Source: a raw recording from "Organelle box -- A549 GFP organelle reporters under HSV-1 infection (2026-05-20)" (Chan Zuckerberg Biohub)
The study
Live A549 human lung adenocarcinoma cells, each well carrying one of eight GFP-tagged organelle markers, were left uninfected or infected with mCherry-tagged herpes simplex virus 1 at MOI 3 and imaged on a spinning-disk confocal every 3 h. The collection allows each organelle marker to be compared with and without infection.

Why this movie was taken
It is one field of the uninfected control for the MAP4 marker (well D2, 9 fields); the matching infected well is C2 (16 fields). Nobody chose it for what it shows, so it may be uneventful. Four panels show the same field: top left, GFP-MAP4 (microtubules), a maximum projection that may not span the whole cell depth; top right, label-free phase, one plane; bottom left, the viral mCherry channel, one plane (no virus was added to this well); bottom right, Hoechst (DNA), one plane. There are 8 frames, at 0 to 21 h after virus was added to the infected wells; 0.349 µm per pixel. Fluorescence has fixed contrast and gamma 0.7; the brightest parts can saturate. Bleaching, drift and focus are uncorrected. Cells can move, divide or detach unseen between frames. Fields of one well may overlap and are not independent replicates.

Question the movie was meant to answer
How do the MAP4 signal, cell shape, cell number and nuclei look over 21 h without infection, as a baseline for the infected well?

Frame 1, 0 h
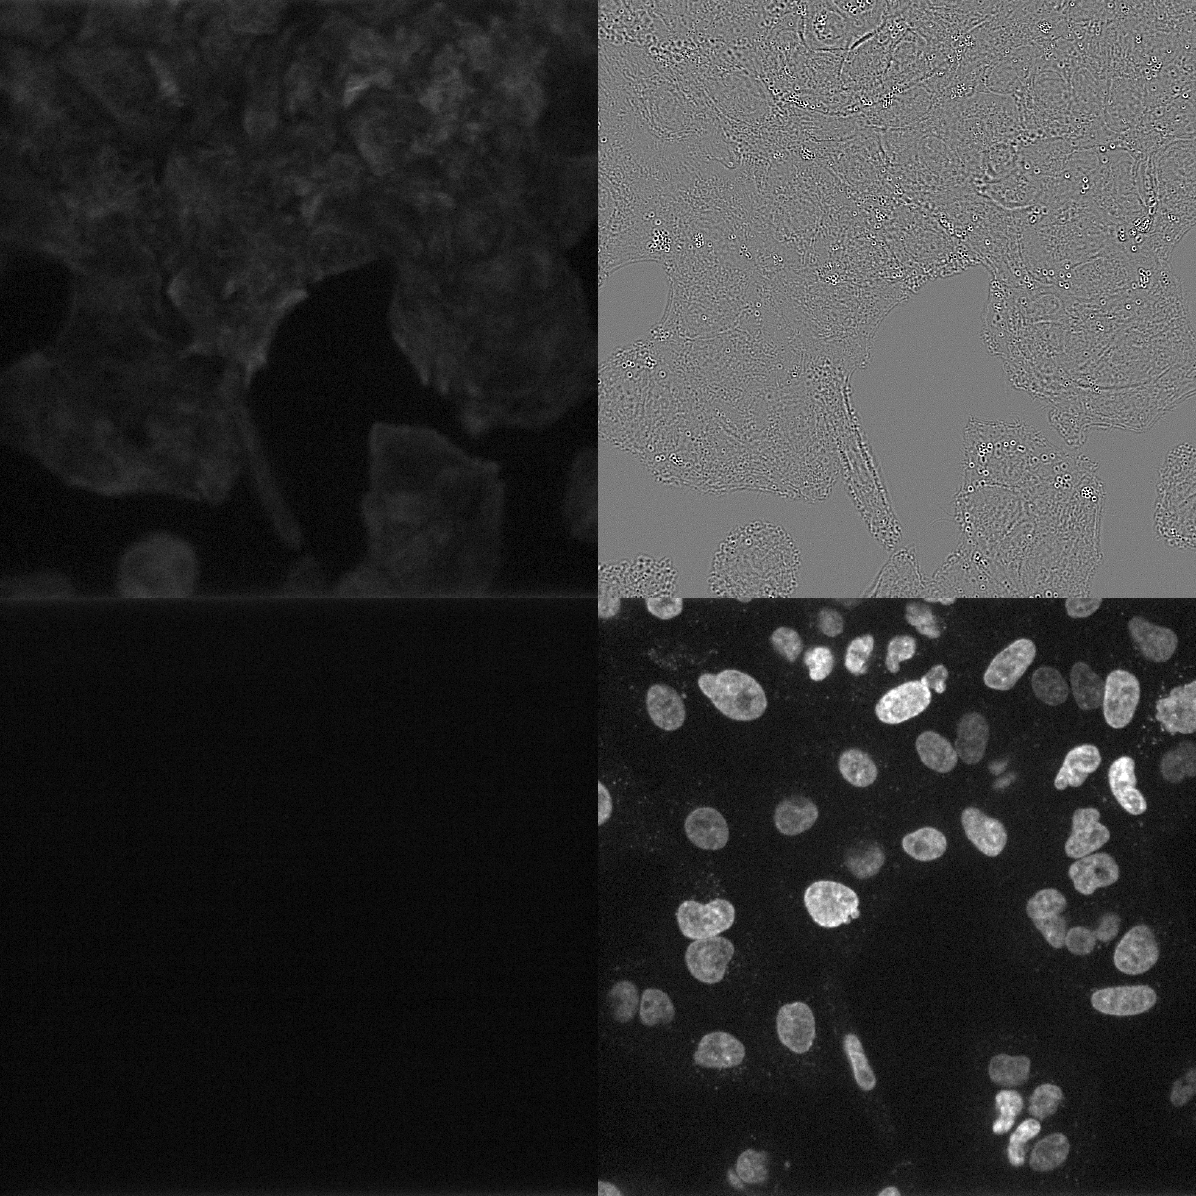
These are A549 lung adenocarcinoma cells, an epithelial line that spreads on the substrate and joins into sheets. GFP-MAP4 binds along microtubules, the tracks for organelle transport and the material of the mitotic spindle. MAP4 is known to promote microtubule assembly and stability. Incoming HSV-1 capsids are known to ride dynein along microtubules to the nucleus, and infection can later rearrange the array. This uninfected well shows what the cells do on their own over 21 h, and its mCherry channel is dark, as expected.

At the start the cells form a nearly continuous sheet with cell-free bays along its edge. Smaller groups, a rounded-up or poorly spread cell and a slender cell with a matching elongated nucleus lie near or beyond that edge. The MAP4 signal is dim and uneven, with fibrous streaks in some cells that probably mark microtubule bundles; single microtubules are not resolved.

The nuclei vary in size, Hoechst intensity and outline, and several are lobed or budded even without virus. This fits an aneuploid cancer line, though a single focal plane adds to the differences in intensity. Two small parallel DNA bars within the sheet suggest a cell in late anaphase or telophase, so the population is probably cycling.

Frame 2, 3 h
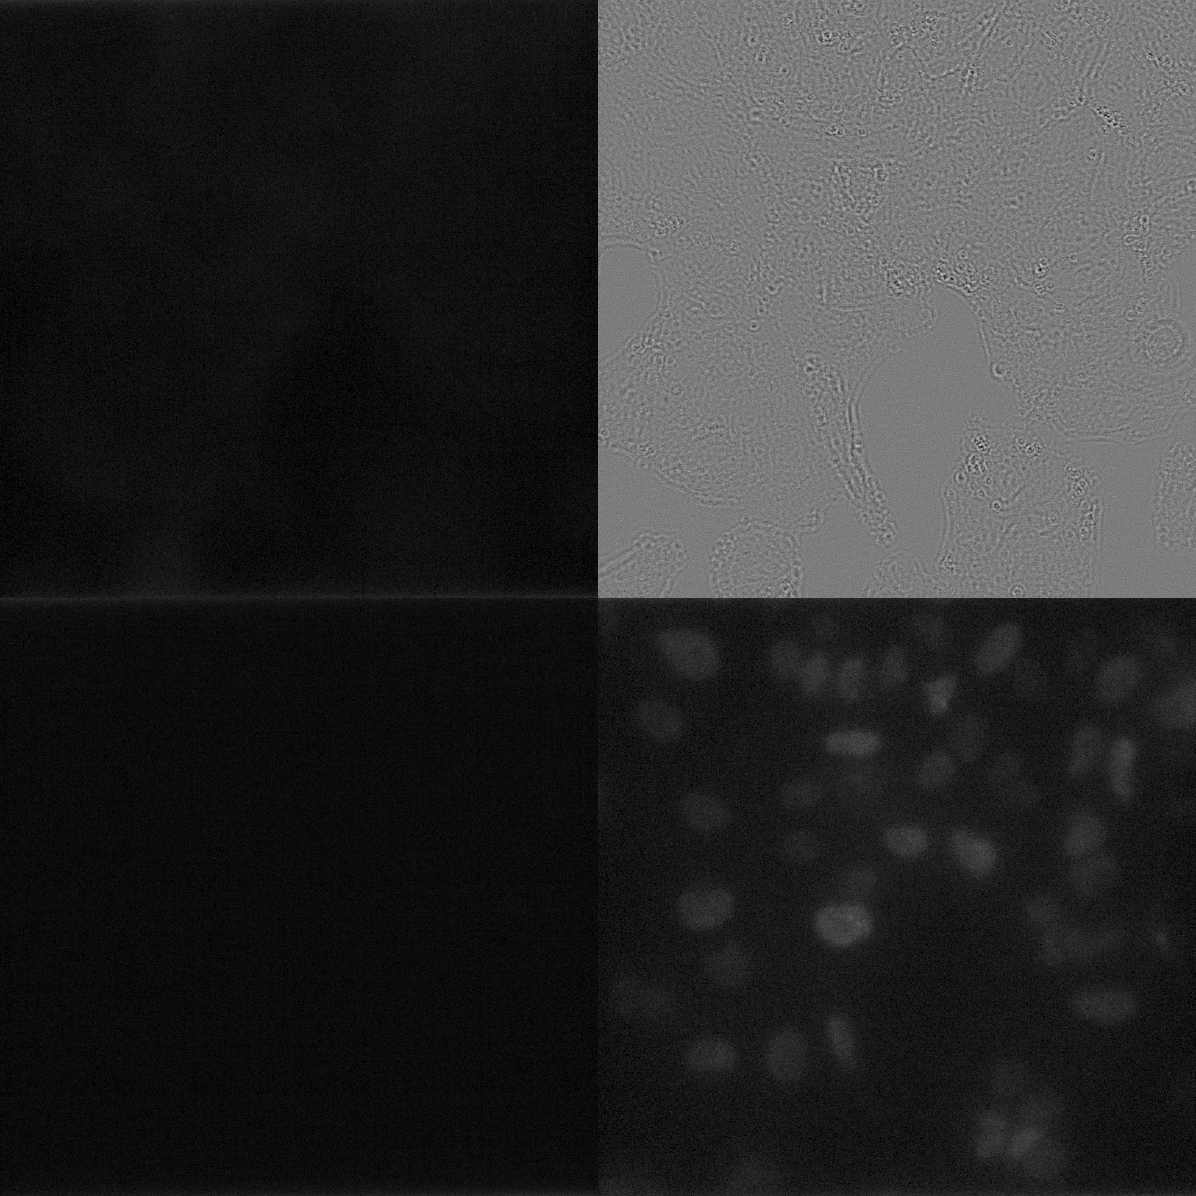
The sheet stays attached and spread, with modest remodelling of its margin and some internal movement. Phase still outlines the cells, the slender cell persists beside the bay, and the lower left margin has extended toward the rounded or poorly spread cell beyond it. Several recognisable nuclei have shifted in different directions, so cells or nuclei are moving within the sheet as well as any stage drift. This probably reflects actin-driven spreading at free edges while junctions hold neighbours together.

Near the right edge a cell has rounded up around a compact DNA spot. It is probably in mitosis, although blur hides the chromosomes.

The near-total loss of MAP4 signal should not be read as microtubule breakdown: Hoechst and phase detail are dimmed and blurred across the field at the same time, so focus loss is the likely cause. Microtubule organisation and chromatin texture cannot be judged here.

Where the two DNA bars lay, two faint, broader nuclei now sit side by side. They could be daughters re-forming interphase nuclei, although blur also broadens them. The mCherry channel remains dark.

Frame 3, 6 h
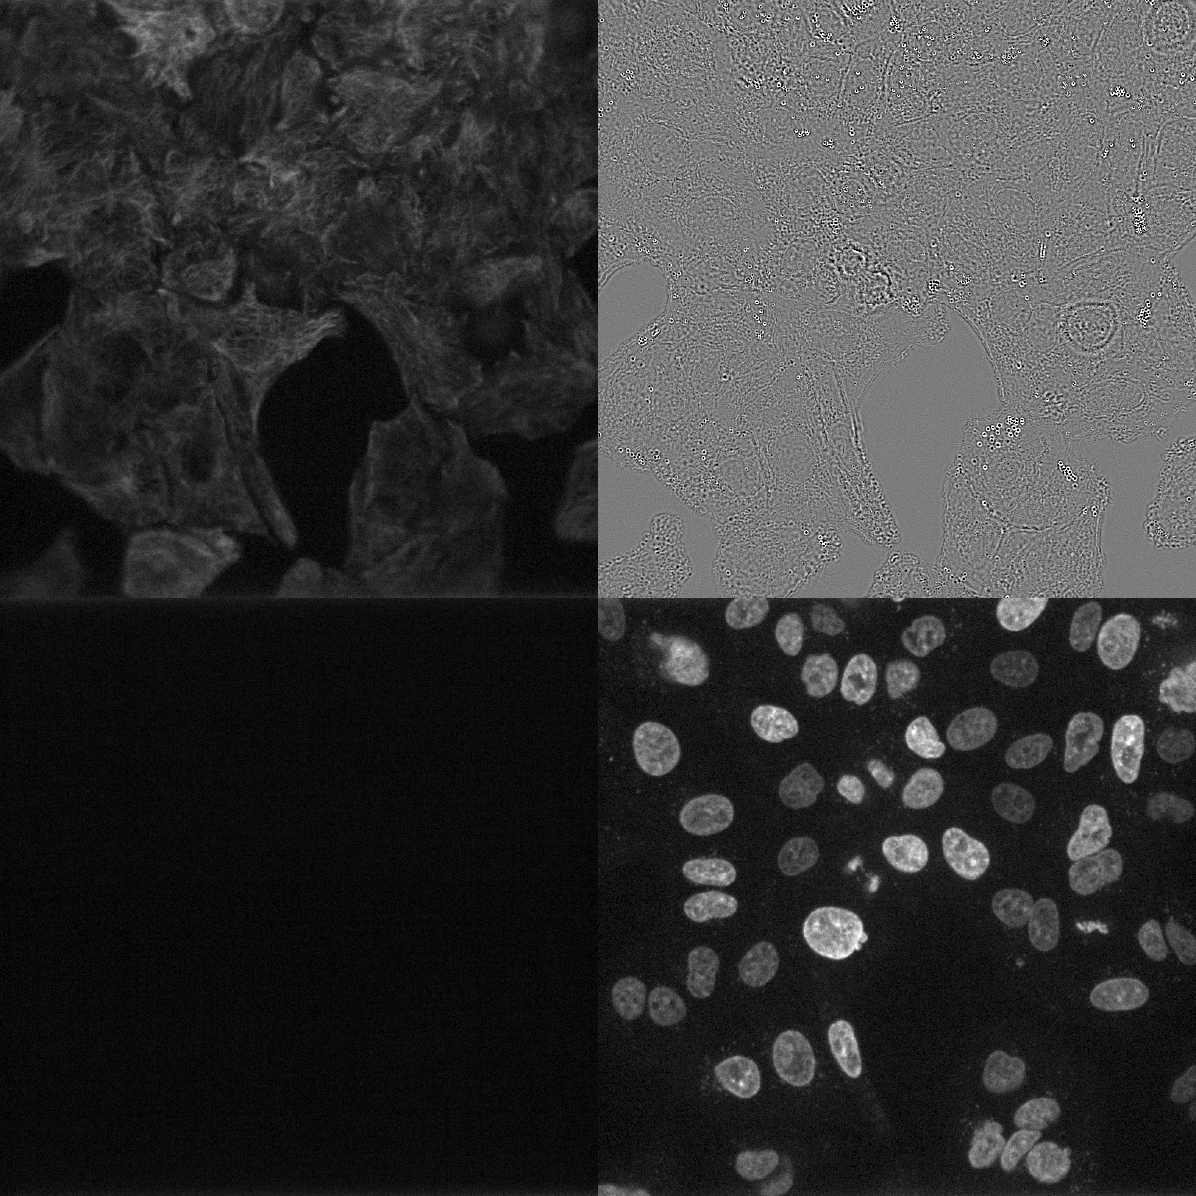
The sheet is cycling actively and has closed much of its free space. Two condensed, bar-like chromosome sets look like metaphase plates seen edge-on, each in a round phase outline. Above the central bay, two compact DNA masses in paired round outlines fit anaphase or telophase. Near the right edge, the round cell with a compact DNA spot at 3 h is replaced by two adjoining nuclei, and in the left part of the sheet a close parallel pair lies near where one nucleus was seen. Both are probably divisions completed between frames; a pair of small, compact nuclei higher in the sheet may be another.

The cell group at lower right has met the sheet, cutting the central bay off from the right-hand gap, and the round cell below the sheet has spread and reached its margin. Cell-free area is down by more than a third from 0 h.

The return of MAP4 fibres together with sharp Hoechst supports focus loss at 3 h. Interphase arrays run along the slender cell and fan into the protrusion beside the bay, where they probably support its shape and transport. No clear spindle is resolved, perhaps because rounded cells rise beyond the projected depth. The large budded nucleus carries about twice the in-plane Hoechst signal of two bright neighbours, which fits polyploidy or past missegregation, without virus, though one plane is a rough measure. mCherry stays dark.

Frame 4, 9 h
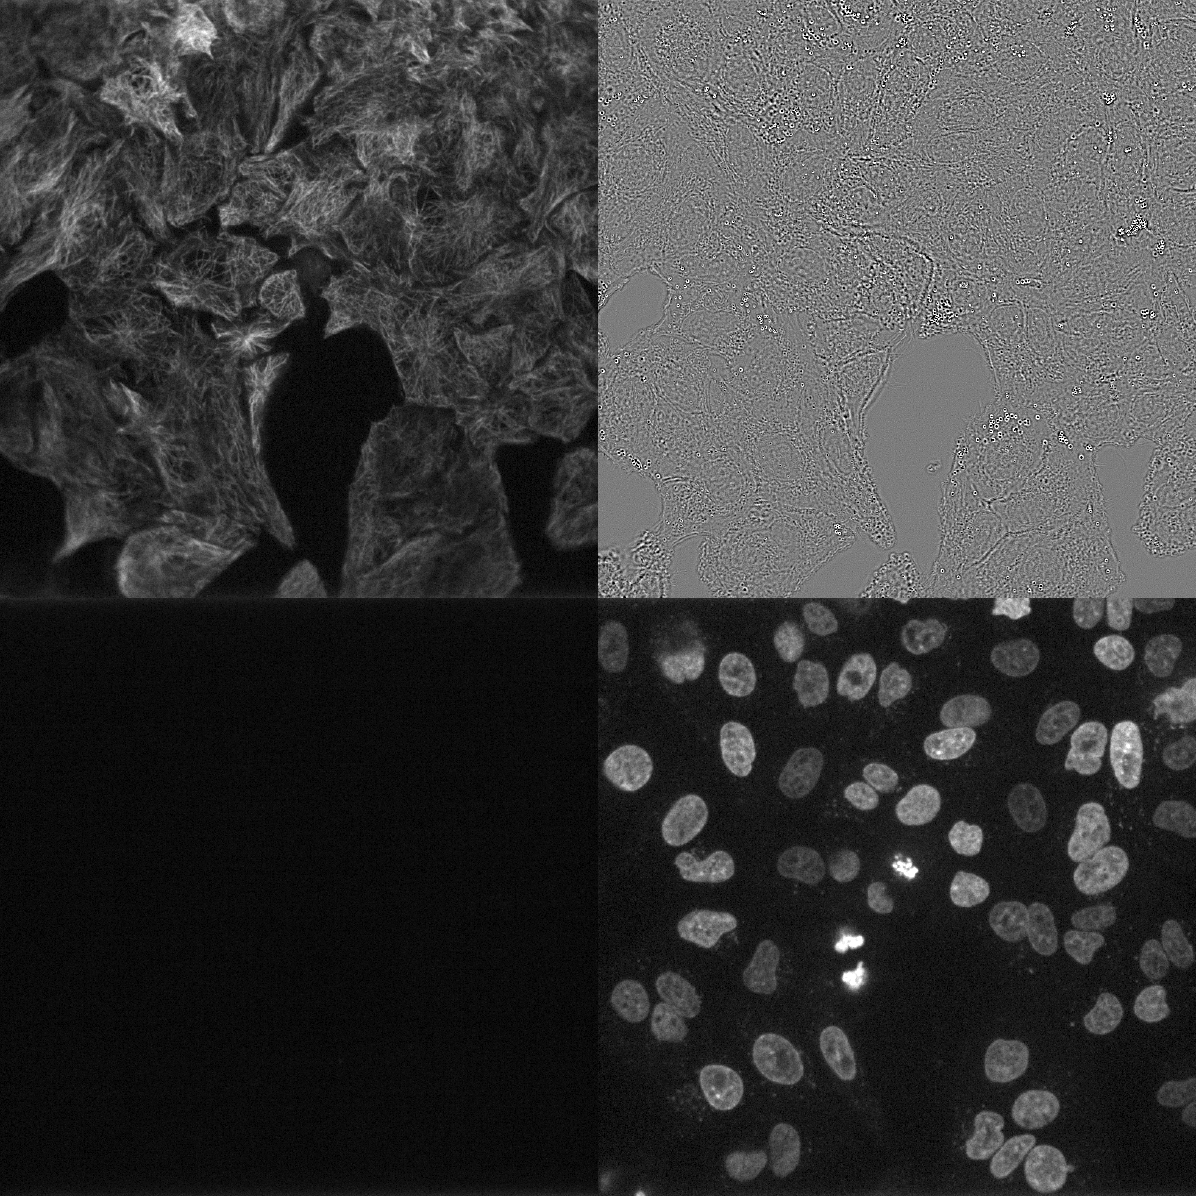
Cells that were mitotic at 6 h have divided, and others are entering or finishing division. At the large budded nucleus's former site lie two very bright, irregular DNA masses about 12 µm apart. A MAP4-dark cleft and a phase boundary run between them, so that cell is probably in telophase with cytokinesis well advanced. MAP4 forms a bright radiating focus over the upper mass, probably an aster, and a fibrous array already fills the lower daughter. The MAP4 fan beside the bay is gone, which fits mitotic retraction; phase still shows cell material in part of that gap.

The compact pair above the bay has become two dim, rounded nuclei farther apart, and the right-hand plate is replaced by a nuclear pair. Of two large bright nuclei above the bay, one is replaced by two smaller nuclei, each with about half its Hoechst signal, so it has probably divided since 6 h. The other is replaced by a clumped DNA cluster inside a round, faint MAP4 haze: prometaphase is likely, but apoptotic condensation is possible.

Interphase microtubules now form dense, curved networks and bundles. MAP4 sharpens and brightens across the field while Hoechst, taken in one plane, hardly changes. A better MAP4 focal range is likely, perhaps with more reporter, so this does not demonstrate stabilisation. mCherry stays dark.

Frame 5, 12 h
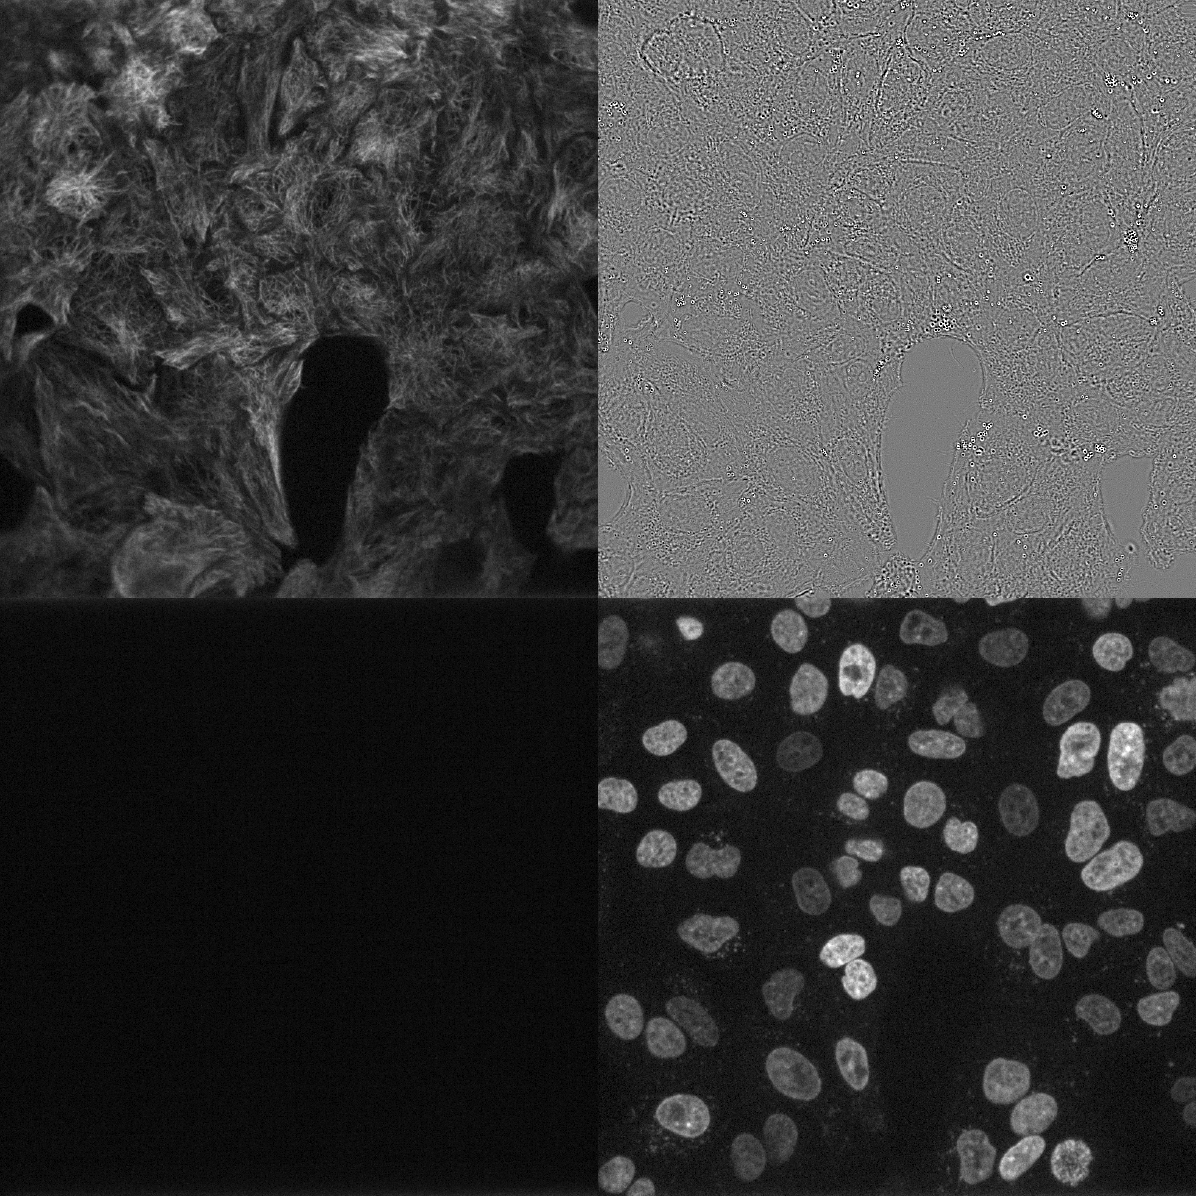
Cells that were dividing at 9 h have returned to interphase, and the sheet is closing its gaps. The two condensed DNA masses beside the bay are now abutting, ovoid nuclei with textured chromatin, and the MAP4 aster there has given way to a fibrous network, as expected when daughters rebuild interphase arrays. The clumped DNA cluster has gone, leaving more nuclei locally and no obvious fragments, which favours mitosis over apoptosis. Additional, smaller nuclei at the left suggest further unseen divisions, though migration could contribute. Near the lower right, a round nucleus has coarse, speckled chromatin, probably prophase.

The bay's upper inlet has filled, and the left and right gaps have narrowed. Respreading daughters and advancing margins probably both contribute. MAP4 bundles follow the bay's left edge, where they may support cell elongation; actin probably drives the advance but is unlabelled. In the upper left, a small, bright DNA body could be a mitotic chromosome mass or a shrunken nucleus. mCherry stays dark.

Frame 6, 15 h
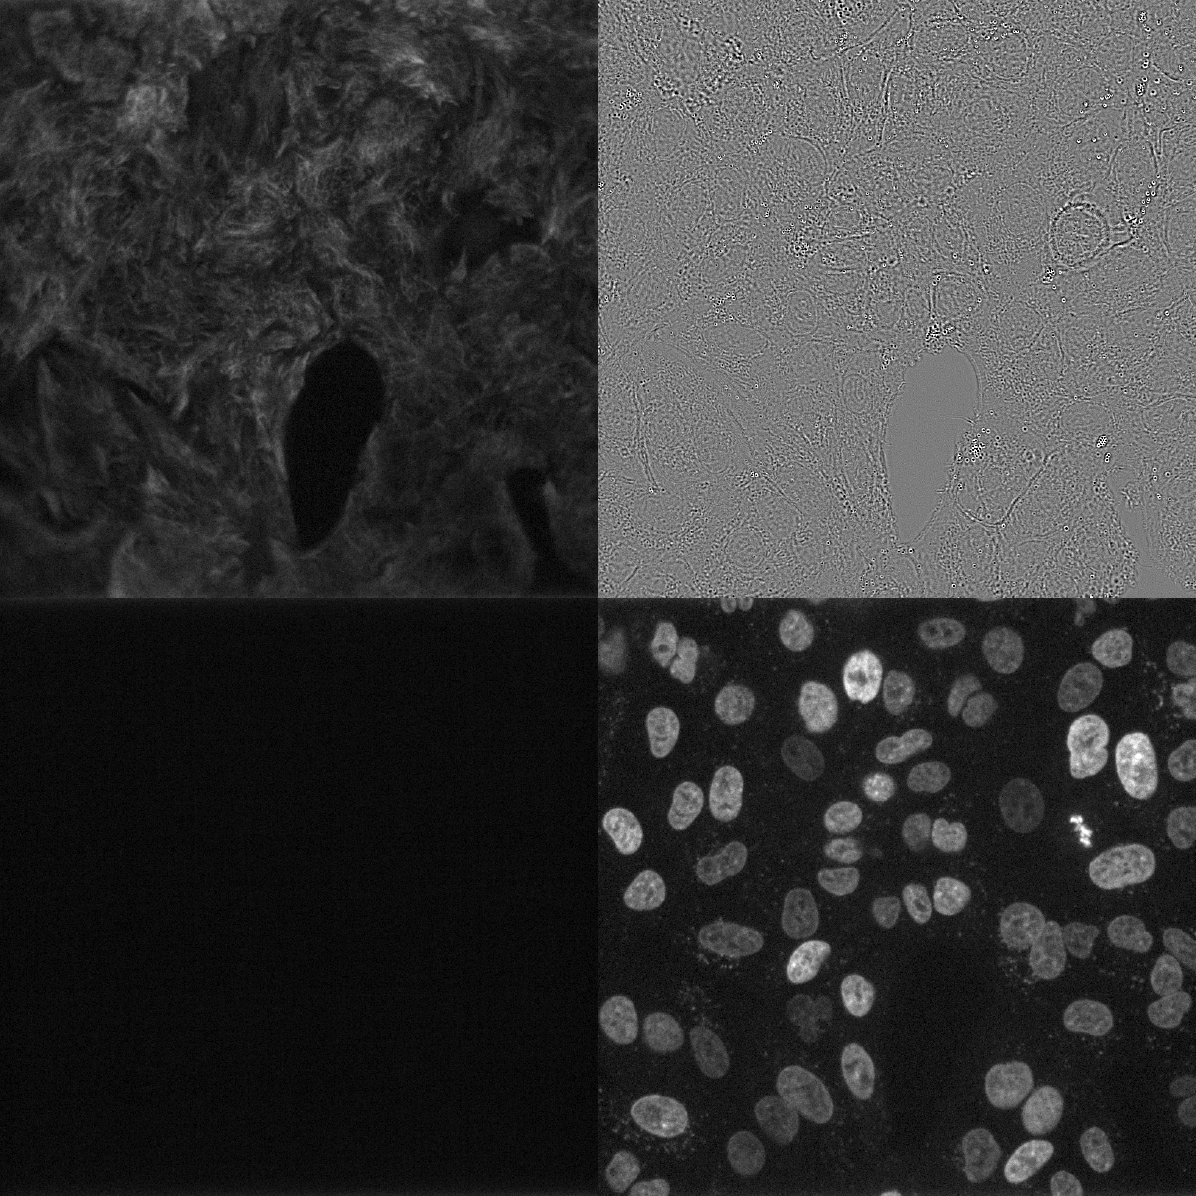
The sheet keeps proliferating and sealing its gaps. In the right part of the sheet, one of two large neighbouring nuclei is replaced by a compact, irregular chromosome bar inside a rounded phase outline, so that cell has probably reached prometaphase or metaphase. MAP4 is dark there with no spindle visible, as expected if the rounded cell rises beyond the projected depth. The small bright DNA body at upper left has given way to two abutting nuclei, which favours mitosis over a shrunken nucleus. The coarse, speckled nucleus is replaced by two smaller ones, which fits division. The daughters beside the bay have moved apart, probably as they respread.

The two left-hand gaps have closed, while the bay and right gap have narrowed, probably through spreading and crowding.

MAP4 is dimmer and blurrier across the field, yet fibres persist and Hoechst remains fairly sharp. A shift in the MAP4 focal range is likelier than synchronous depolymerisation; bleaching may contribute. mCherry stays dark.

